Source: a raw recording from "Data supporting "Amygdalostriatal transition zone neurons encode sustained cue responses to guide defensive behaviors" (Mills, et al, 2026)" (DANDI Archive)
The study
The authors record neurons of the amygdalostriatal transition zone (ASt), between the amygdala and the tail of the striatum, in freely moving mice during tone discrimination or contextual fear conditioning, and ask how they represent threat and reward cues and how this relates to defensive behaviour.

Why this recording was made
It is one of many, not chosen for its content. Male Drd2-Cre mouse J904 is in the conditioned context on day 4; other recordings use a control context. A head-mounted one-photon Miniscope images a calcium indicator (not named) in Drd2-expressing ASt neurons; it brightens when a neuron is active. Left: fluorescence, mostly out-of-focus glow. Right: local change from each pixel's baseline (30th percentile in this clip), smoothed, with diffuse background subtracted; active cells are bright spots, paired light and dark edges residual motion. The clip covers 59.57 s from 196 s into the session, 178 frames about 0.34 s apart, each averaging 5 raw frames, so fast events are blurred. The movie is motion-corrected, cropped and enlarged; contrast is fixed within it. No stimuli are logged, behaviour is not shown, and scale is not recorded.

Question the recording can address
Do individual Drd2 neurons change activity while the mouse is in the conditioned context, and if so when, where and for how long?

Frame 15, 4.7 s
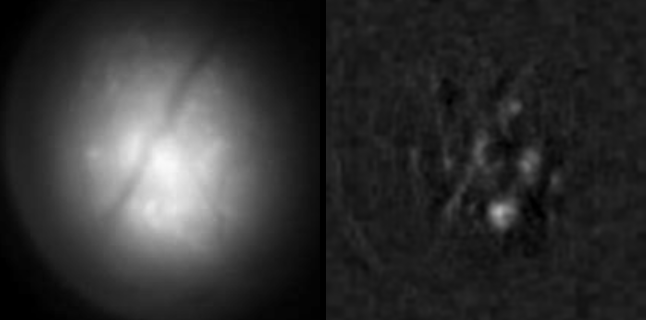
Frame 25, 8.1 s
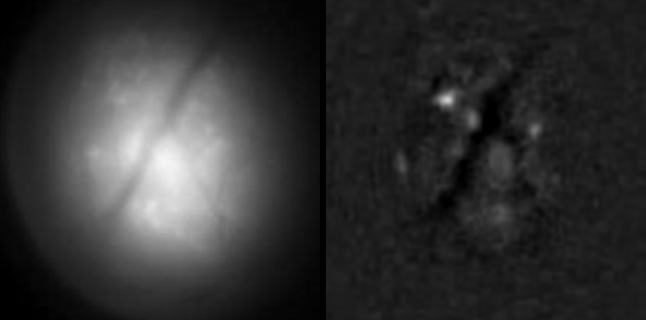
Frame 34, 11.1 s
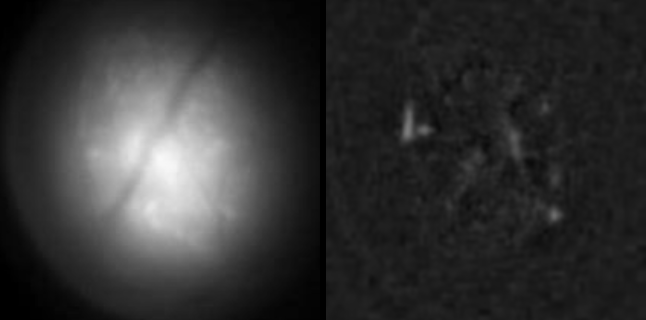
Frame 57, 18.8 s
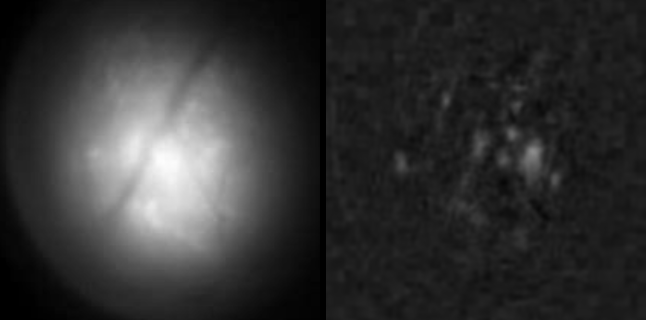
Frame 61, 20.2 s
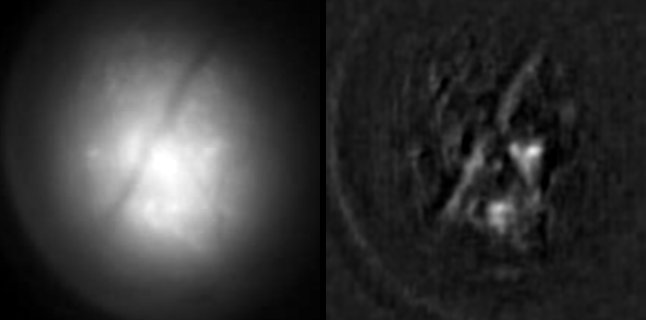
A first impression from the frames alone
The same three sources may light in the same order about every 15.5 s. Seen: the close neighbour fires near 1.3, 17.5 and 33.0 s. The broad flank-side source follows at about 3.4, 18.8 to 19.5 and 34.7 s, and the deepest broad source at about 4.7, 20.2 and 35.7 s, at nearly the same sites each time. The deepest source is active again at 50 to 50.8 s, alongside a nearby but slightly displaced flank-side source, so the fourth cycle is only partial. Two near-silent spells, 14.8 and 30.3 s, are also 15.5 s apart. The notes describe these as separate reactivations and do not mention common spacing or order. Inference: the neurons may follow a slow arousal or input rhythm, or the mouse may repeat a behavioural loop such as a circuit of the chamber or scan-and-pause bouts. Periodic tissue shift or blood change could also brighten the broad sources. Against a strict clock, the close neighbour also fires near 24 and 40 s, and there are only three to four cycles, picked out after viewing.

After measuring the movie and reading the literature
One spot lit four times, 15 seconds apart
In one minute of recording from one freely moving mouse, one bright source (probably a nerve cell) in a region between the amygdala and striatum lit four times about 15 seconds apart, and before three of those four two nearby sources lit first in the same order, but the minute is too short to tell a rhythm from repeated behaviour or chance.

The test that matters most could not be run: nothing available here shows behaviour, breathing or the rest of the session, so no cause is established.

Drd2 neurons of the amygdalostriatal transition zone were imaged in one mouse (J904) in its conditioned context. The first reader proposed that three sources light in the same order about every 15.5 s.

What is seen is narrower. One of 14 testable sources, the deepest, is clock-like: it peaks at 4.7, 20.2, 35.3 and 49.8 s, at one site within 2 px, with fast rise and slower decay, and also in the left panel. Before three of its four events the close neighbour and then the flank source light. Before the fourth the neighbour is silent and the flank event is at a displaced site, smaller, probably another source. Only 3 of 8 neighbour events and 3 of 6 flank events belong to the sequence, and the quiet spells said to be 15.5 s apart are three of them unmatched by spells at 6.7, 37.7 and 57.9 s.

The statistics are modest. Deep-source regularity has p = 0.03 after correction for 14 sources. The order has p = 0.007 to 0.052 by window, or 0.012 to 0.079 if the doubtful fourth flank event is added. Ordered triplets are in excess at about 0.04. A population test peaks at 15.5 s, but weakens to 0.03 and 0.18 without overlapping sources and disappears without the named sources, their neighbours and the vessel edge. It is therefore local.

Artefact is not wholly excluded. The horizontal shift changes sign across the deep events, but correlates 0.67 with the flank source. The vessel edge is bright at three of four deep events, and regressing out shift, light and vessel nearly removes the 20.2 s deep peak while leaving the other three.

None of three other Drd2 movies, from two other mice, shows the 15.5-s recurrence or an excess of ordered triplets. One control-context movie has a different source firing five times 13.2 s apart, so regular firing is not special to the conditioned context.

My best inference is repeated behaviour recruiting a few partly reliable cells, about 45%, with chance and selection close behind. The nearest result opened, PMC9897731, shows movement-onset responses in neighbouring indirect-pathway neurons, without order or period. The source paper, PMC13592531, reports no context effect and no freezing correlation, and the passages I read contain no recurrence analysis. New, if real, is only the ordered recurrence, in one minute of one mouse. The deposited full session and behavioural video could settle it.

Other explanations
1. Chance plus selection after viewing (about 35%). For: picked from dozens of sources in one minute; order p 0.007-0.08 by window and event list; conservative population tests 0.03 and 0.18; J907 gives its own lag peak at 28.6 s (p = 0.003 / 0.025) and J908 control one at 25.9 s (0.057 / 0.14). Against: deep regularity corrected p = 0.03; triplet excess about 0.04.
2. Intrinsic or brain-state rhythm near 15 s (about 10%). For: deep CV 0.03-0.04; another cell in another mouse every 13.2 s, CV 0.04. Against: four events; 1 of 14 sources clock-like; global brightness has no 15-s peak (autocorrelation 0.02-0.24).
3. Motion, focus or blood making a substantial part of the pattern (about 10%). For: horizontal shift correlates 0.67 with flank and has autocorrelation 0.33-0.45 at 15.1-15.8 s; vessel edge high at 3 of 4 deep events; the 20.2 s deep event nearly vanishes after nuisance regression, and frame 61 is visibly distorted. Against: shift at the deep events is +0.48, +1.18, +0.15, -0.81 px (sign changes); vessel is not raised at 49.9 s; 3 of 4 deep and all 3 sequence flank peaks survive regression, which can also remove true signal.
4. Optical bleed: inflates population and triplet counts, but cannot make peaks 1-2 s apart at sites up to 79 px apart.

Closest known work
Nearest by region and cell type: PMC9897731 (opened, passages): Miniscope imaging of ventral tail-striatum D1 and Adora (indirect-pathway) neurons; responses to movement onset after freezing. Differs: event-locked averages, no order or interval. What is left as new: only the spontaneous ordered recurrence near 15 s, in one minute of one mouse.
PMC13592531 (opened, passages): same data; no context effect, no freezing correlation; recurrence not found.
PMC11057506 (opened, passages): dorsolateral striatal cells recruited unreliably with self-initiated movement; fits the drop-outs; no period.
PMC10435545 (opened, passages): dorsal direct and indirect neurons encode turns, rearing and other open-field behaviours; supports a behaviour-repeat account; no fixed-interval order.
PMC10781645 (opened, passages): periodic sequences over tens of seconds to minutes in entorhinal cortex of head-fixed running mice, nearly all cells; similar idea, other region, far larger group.
PMC7244196 (abstract only): infra-slow synchronous ensembles in accessory olfactory bulb.

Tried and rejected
- Could processing make it? No duplicate frames (minimum frame difference 1.37, median 1.82). Averaging 5 raw frames and smoothing over 3 blurs about 1 s: it can blur order within that, not create a 15-s interval. Baseline and background subtraction are not the source of the deep events, which show in the left panel. The one-photon image projects depth, so a 'source' may be more than one cell. The excerpt is one minute of a longer session, chosen by others: four cycles cannot establish a rhythm.
- Saturation: the deep source is well below white (ROI mean about 4.4 of 8.3).
- Rigid motion alone as the deep signal: rejected for sign; a motion or vessel contribution at 20.2 s is not excluded.
- Field-wide rhythm: rejected; the first p<0.001 was inflated by overlapping sources.
- Fixed-lag pairs: 29 against 22.2, p = 0.034; other movies p = 0.61, 0.99, 0.14.
- Specific to conditioned context: not supported; a control-context source fires at 0, 13.8, 26.9, 40.4, 52.8 s.
- Hand-added flank event in my first order test: retested without it.
- Drd1a tone movies not opened: 21 s is too short.

